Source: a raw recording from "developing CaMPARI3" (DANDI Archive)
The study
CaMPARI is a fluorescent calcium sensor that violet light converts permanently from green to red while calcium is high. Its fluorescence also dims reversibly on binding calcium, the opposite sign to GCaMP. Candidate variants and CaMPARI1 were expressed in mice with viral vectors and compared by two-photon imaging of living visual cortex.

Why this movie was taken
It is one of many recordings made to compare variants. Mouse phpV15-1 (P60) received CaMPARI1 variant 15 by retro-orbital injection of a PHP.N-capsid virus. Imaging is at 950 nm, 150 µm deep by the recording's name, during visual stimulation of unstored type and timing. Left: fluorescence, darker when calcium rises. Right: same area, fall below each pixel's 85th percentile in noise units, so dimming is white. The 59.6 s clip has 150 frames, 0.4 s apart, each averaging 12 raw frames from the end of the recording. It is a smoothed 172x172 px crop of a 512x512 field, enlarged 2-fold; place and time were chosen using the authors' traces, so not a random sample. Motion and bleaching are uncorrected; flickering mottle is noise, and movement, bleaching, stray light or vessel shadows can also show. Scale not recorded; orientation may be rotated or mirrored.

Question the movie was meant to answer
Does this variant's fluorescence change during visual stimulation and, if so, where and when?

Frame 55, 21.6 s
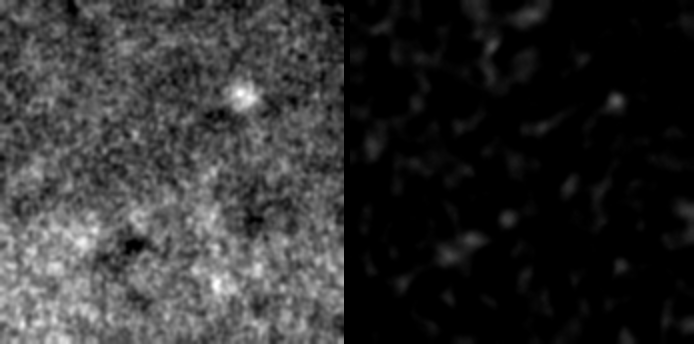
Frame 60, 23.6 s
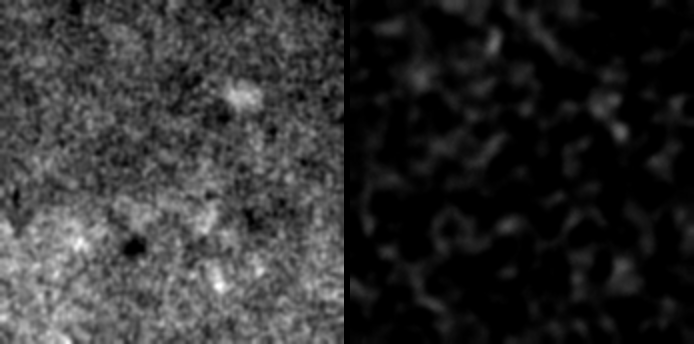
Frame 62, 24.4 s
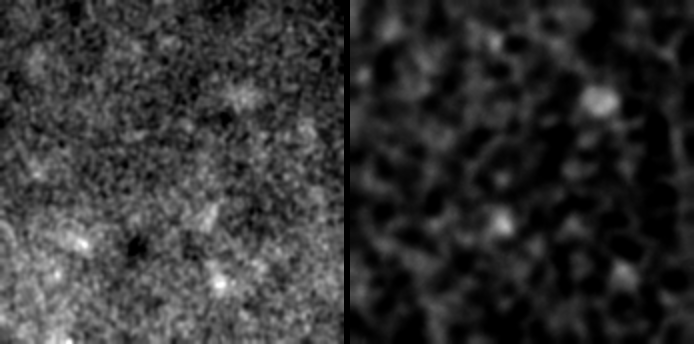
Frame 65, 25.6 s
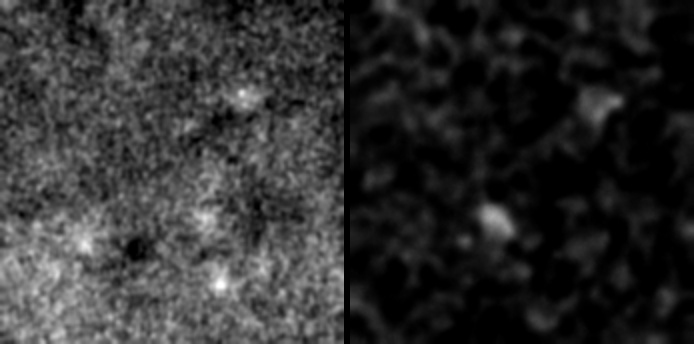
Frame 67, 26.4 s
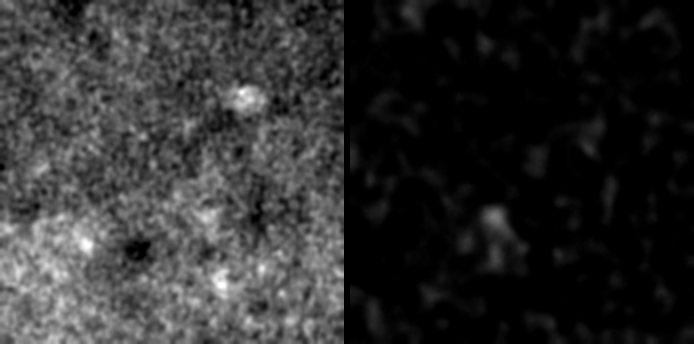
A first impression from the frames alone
Two separated cell-sized structures dim together but recover about a second apart. Seen: from 24.4 s dimming fills most of the compact body, and a similar-sized patch beside the dark gap dims with it. At 25.6 s the body is already returning while the patch is still fully dimmed. At 26.4 s only the patch remains, and it is back to normal by about 28 s. Nothing else in the clip reaches this strength. Established: calcium binding reversibly dims CaMPARI. Inference: two neurons recruited by a common input, one firing longer, fit best. One excitation change or one rigid shift cannot give two recovery times, but a local depth shift could affect part of the event. Stimulus times are missing and the event occurs once.

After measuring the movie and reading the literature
Two brain spots dim together, recover separately
In one event in a mouse's visual cortex, two cell-sized spots carrying a sensor that dims with calcium darkened together and recovered about 1.3 seconds apart, most likely two neurons active for different times, although the tissue also moved just beforehand.

No second colour channel, depth correction or stimulus log exists here, so calcium as the cause is inferred, from one event in two spots.

CaMPARI dims when calcium rises, so a spot that darkens and returns is a candidate active cell. A bright compact body (A) and a faint patch beside a dark gap (B) stand out at frames 62-66. After aligning the field without these spots and subtracting their surroundings, A fell by 18.0 units and B by 14.9; 400 discs elsewhere never fell more than 9.5, and the spots themselves never more than 7.0 outside the event. Half-recovery differed by 1.22 s (0.35 to 2.04) using the spots' own noise. Onset and total duration did not differ significantly.

Processing does not make this difference: smoothing and 12-frame averaging act equally on both spots, and equal simulated dips gave at most about 0.4 s (95%). The excerpt was chosen for its clearest dip, so it says nothing about how often this happens.

Movement is the strongest rival. The tissue shifted up to 2.4 px just before the event; field contrast was lowest at frame 63; contrast around A dropped to 0.76 and recovered with A. Yet an equal contrast loss at frames 57-58 came with a fall of only 4-6 in A, and B stayed dark after contrast around it had returned. An earlier shift (frames 29-33) and an earlier field-wide dimming (frames 19-22) caused no dip in either spot. B's dip is therefore the safer one; part of A's may be focus.

Was it visual? A related study used eight gratings, 4 s each with 4 or 8 s gray, five times. The 4 s version takes 320 s; this recording lasts 321.3 s. Another mouse's field dimmed at 4.3-4.7 s of every 8 s period in 8 of 8 cycles. On that clock the event lies in a grating window, and each direction returns only every 64 s. But the clock is clear in just 1 of 6 movies, and 2 lean the other way. B's later weak dip was found post hoc.

'Two neurons with common input, one firing longer' goes too far: clearance, sensor level or a non-somatic process could do the same, and 0 of 5 other movies repeat the pair. The nearest paper opened, PMC9871923, already reports grating-evoked dimming of CaMPARI1 neurons. What remains is a single, probably ordinary example. The full recording, folded at 64 s, would test it.

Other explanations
1. Focus or depth shift with the movement: about 20% as main cause of at least one dip, chiefly A. For: movement precedes the event; A's shoulder (about -6, frames 57-60) overlaps it; contrast around A falls to 0.76 at frame 63 and recovers with A. Against: A's contrast over its ring, about 32 units, falls by 18, or roughly 56%, against 24% around it; at frames 57-58 contrast around A was just as low (0.78-0.82) and A fell only about 4-6; movement at frames 29-33 gave no dip (A +2.4, B +2.7). A mixture (part focus, part calcium) in A is plausible and could alter its recovery time.
2. Field-wide gain change: below 3% as sole cause. A line fitted elsewhere predicts 188.7 (A) and 176.0 (B); observed 178.9 and 164.4.
3. Noise or selection: below 2% for the dips. The clip was chosen for its clearest dip, so finding one dip is expected and carries no information on frequency.
4. Spontaneous rather than grating-driven activity: about 30% within the calcium reading.
5. Same firing but different calcium clearance, buffering or sensor level: cannot be separated from longer firing.
6. Dendrite or astrocyte rather than soma: not excluded, especially for B.

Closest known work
Nearest: PMC9871923 (opened): CaMPARI1 neurons in mouse V1 dim during gratings, 950 nm, 30 Hz, about 10% median peak. Same: transient cell-sized dimming. Differs: AAV injection, not PHP.N variant 15; no pairwise recovery comparison in the passages read. Left as new: only one example of two co-timed dips with different recovery in variant 15.
PMC6202339 (opened, passages): CaMPARI1 k_off 0.29 per s in vitro (half-time about 2.4 s, my calculation). A here half-recovers within about 0.9 s of its minimum (frame 63 = 24.8 s to 25.65 s); variant, temperature or focus could explain it.
PMC4040453 (opened, passages): shared trial-to-trial variability of V1 cell pairs by calcium imaging; not CaMPARI.
PMC5955581, PMC4739777 (openings only): co-varying and heterogeneous V1 responses.

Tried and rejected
First shift attempt failed on a library argument. Phase correlation was replaced by a masked template search. Pair search at z<-5 in six movies did not exceed positive excursions, so it is not evidence. The shared 8 s clock was clear in 1 of 6 movies. A-B correlation outside the event, r 0.20, was not informative. The first bootstrap used disc noise, quieter than the spots themselves; it was repeated with their own noise, and the onset difference then lost any hint of significance (P 0.09). Searches on response duration found no direct match.

